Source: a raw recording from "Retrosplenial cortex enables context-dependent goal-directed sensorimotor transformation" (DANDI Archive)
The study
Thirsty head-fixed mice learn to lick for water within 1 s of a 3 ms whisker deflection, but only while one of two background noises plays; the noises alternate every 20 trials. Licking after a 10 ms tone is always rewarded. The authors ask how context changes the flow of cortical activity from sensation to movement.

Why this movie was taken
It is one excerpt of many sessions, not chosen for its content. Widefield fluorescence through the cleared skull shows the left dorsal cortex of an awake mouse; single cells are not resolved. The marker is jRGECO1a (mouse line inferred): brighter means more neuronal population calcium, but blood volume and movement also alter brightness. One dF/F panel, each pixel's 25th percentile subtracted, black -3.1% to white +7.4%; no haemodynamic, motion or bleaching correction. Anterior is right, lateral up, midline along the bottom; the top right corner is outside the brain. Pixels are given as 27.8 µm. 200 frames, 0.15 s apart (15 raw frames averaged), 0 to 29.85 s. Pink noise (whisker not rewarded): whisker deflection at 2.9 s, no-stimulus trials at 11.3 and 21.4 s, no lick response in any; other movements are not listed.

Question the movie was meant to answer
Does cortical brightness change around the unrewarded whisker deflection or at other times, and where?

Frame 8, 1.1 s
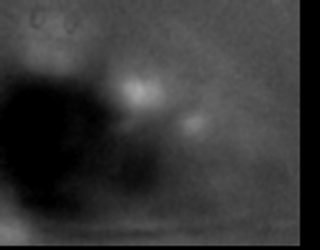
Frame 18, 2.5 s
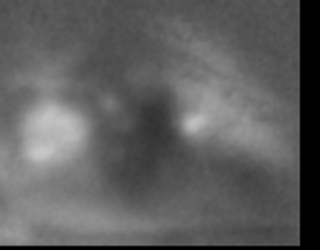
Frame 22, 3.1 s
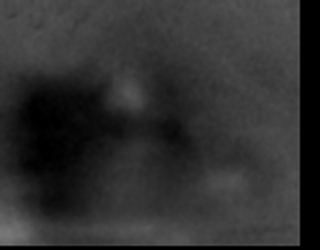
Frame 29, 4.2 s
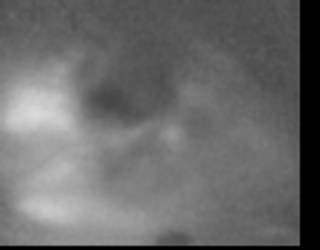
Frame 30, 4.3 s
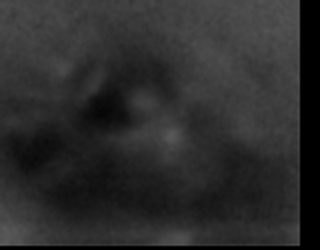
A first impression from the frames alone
Whisker-related and mouth-related cortex often suppress in alternation: each drops to or below its own baseline, in its own outline, when the other fires. Seen: when the anterior-lateral band fires at 0.8, 2.5, 15.3 and 16.2 s, a dark patch with a steep edge lies beside it in or near barrel cortex. When barrel or neighbouring cortex bursts at 10.4, 10.9 and 17.9 s, the band goes dark in the same elongated outline it has when active. Exceptions are visible: at 4.8 and 24.6 s both regions are active, and at 28.8-28.9 s the band is dark with little or only a small barrel focus. The notes quantify barrel-frontomedial coupling but not this opposition. Inference: inhibition between face territories, or alternation between whisking and mouth movement, could do this. It matters here because the task asks how a whisker signal is kept from or passed to licking areas. A clear barrel burst could go with suppression of the mouth region when no lick follows.

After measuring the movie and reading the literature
Whisker and mouth areas do not really alternate
In this mouse the whisker and mouth parts of the cortex sometimes look like a see-saw in single snapshots, but over the 30 s clip such moments (21 of 200 frames) are no more common than chance (29 expected), and in four other calcium movies the two areas brighten and dim together.

First, what could not be tested: whisking and jaw movement, inhibition, blood-volume correction and the comparison of lick with no-lick trials all need data not supplied. What could be tested, whether the two areas oppose each other more than chance, came out against the claim.

The proposal is that whisker cortex and the mouth-related band behave like a see-saw. Some snapshots are real. At 0.75-0.9 s barrel cortex is among its darkest values while the band is bright; at 10.35, 10.95 and 17.85 s the band is dark while barrel cortex is active. The dark band does take the active band's outline, also in unpicked frames (median Dice 0.66 in the 20 darkest). At 2.5 and 15.3 s, however, barrel cortex is near its median and the dark spot lies beside it.

The rule fails. Only 21 of 200 frames are opposed, against 29 expected when one trace is slid along the other. In the 20 darkest band frames, barrel cortex is low in 9 and high in 5; in the 20 darkest barrel frames, the band is low in 10 and high in 5. The correlation is +0.13, and fast changes correlate at +0.28, above chance. The tests catch moderate injected opposition (68-88%) but not weak (25-35%).

One measurement favours the claim: after removing the whole-field mean, r is -0.23 and opposed frames rise to 45, beyond chance. But that mean contains both areas. Leave them out and r is +0.05, with 29 opposed frames against 29 expected. The calcium-free control shows the same rise and the same loss. A slow r of -0.11 and 7 opposed one-second bins against 4 expected also lean that way, the bins within chance.

It repeats in 0 of 4 other calcium movies, where only 1-13 of 200 frames are opposed and the correlation is +0.59 to +0.77.

What sets this clip apart is fast, poorly coupled brightness: mean correlation between regions is 0.34 against 0.63-0.75. Area-shaped flickers then sometimes coincide with opposite sign, and the eye keeps those. That they are local silent periods of quiet wakefulness is my inference. Baseline subtraction makes a quarter of frames 'below baseline' by definition, and 0.15-s averaging could hide faster alternation.

After the one deflection, both areas dim at 3.15 s and brighten at 3.3 s. The nearest paper, from the same group, shows averaged orofacial suppression after a whisker stimulus in delayed licking (PMC8285666). The source passages I read report resting correlations, not alternation. Nothing new remains.

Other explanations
1. Genuine weak inhibition between face territories (about 5%). For: full-mean partial r -0.23, 45 opposed frames. Against: both vanish when the two areas are excluded from the mean, and tdTomato shows the same inflation of opposed frames; tjS1-RSP (-0.49) and tjS1-visual (-0.43) are more negative. Inhibition itself cannot be tested here.
2. Alternation of whisking and mouth movement (about 4%). Needs video; cannot be run. Against: no excess opposition in the traces; other session of this mouse r +0.74.
3. Haemodynamic, motion or light artefact creating the dark patches (about 3%). For: no correction, and tdTomato also shows large swings. Against: main-clip patches switch within 0.15 s with areal outlines while tdTomato is slow (lag-1 0.95). Not excluded.
4. Projection, averaging or excerpting. Display subtraction of each pixel's 25th percentile is only an offset and leaves correlations unchanged, but makes about 25% of frames 'below baseline' in every pixel. Averaging 15 raw frames (0.15 s) could hide faster alternation; further averaging (0.3, 0.6, 1.05 s) gives r +0.08, -0.05, -0.08, all within null. A 30-s excerpt can overstate chance pairings. No duplicates; 0.4% of in-brain pixels near black; seed maps support the ROIs.
5. Post-deflection orofacial suppression. Band after 2.9 s: 2.0, -1.0, 1.8, 2.6, 1.7, 1.8%; the only dip is shared with wS1 and posterior cortex. One trial; comparison of lick and no-lick trials cannot be run.

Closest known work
PMC8285666 (opened; keyword passages): same group, widefield RCaMP. In expert mice a C2 whisker deflection evokes wS1/wS2 activity followed at once by a transient decrease in tjS1/tjM1, with tjM1 firing suppressed, helping withhold early licking. Same: orofacial suppression after whisker activity. Different: stimulus-evoked, trial-averaged, delayed licking, expert hit trials, one direction; here the dips are spontaneous and not tied to barrel bursts. Nothing is left as new. PMC13313688 (opened): resting correlations, no opposition found. PMC6859494 (not opened): wS1 and tjM1 roles in whisker-to-lick behaviour. PMC5444901 (not opened): up/down transitions in quiet wakefulness. PMC4686423 (not opened): abstract says slow waves are locally regulated.

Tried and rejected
Raw, lagged, differenced, high-passed, slow, binned (0.3, 0.6, 1.05 s) and mean-regressed correlations; 10-s blocks (main 0.24, -0.08, 0.04, 0.45); peak- and trough-triggered values (main: barrel mean at band troughs 0.13 against null 0.66-1.53; band mean at barrel troughs 0.61 against 0.86-2.03, so both dip together); opposition counts against circular shifts; injected-opposition power test; mean with both areas excluded; unpicked outline test; seed maps; clipping and duplicate checks. The only results favouring alternation are the full-mean partial r and opposed count, explained by including the areas in the mean. Not runnable: whisking and jaw video, haemodynamic correction, full sessions, lick versus no-lick comparison. A check was an empty script.

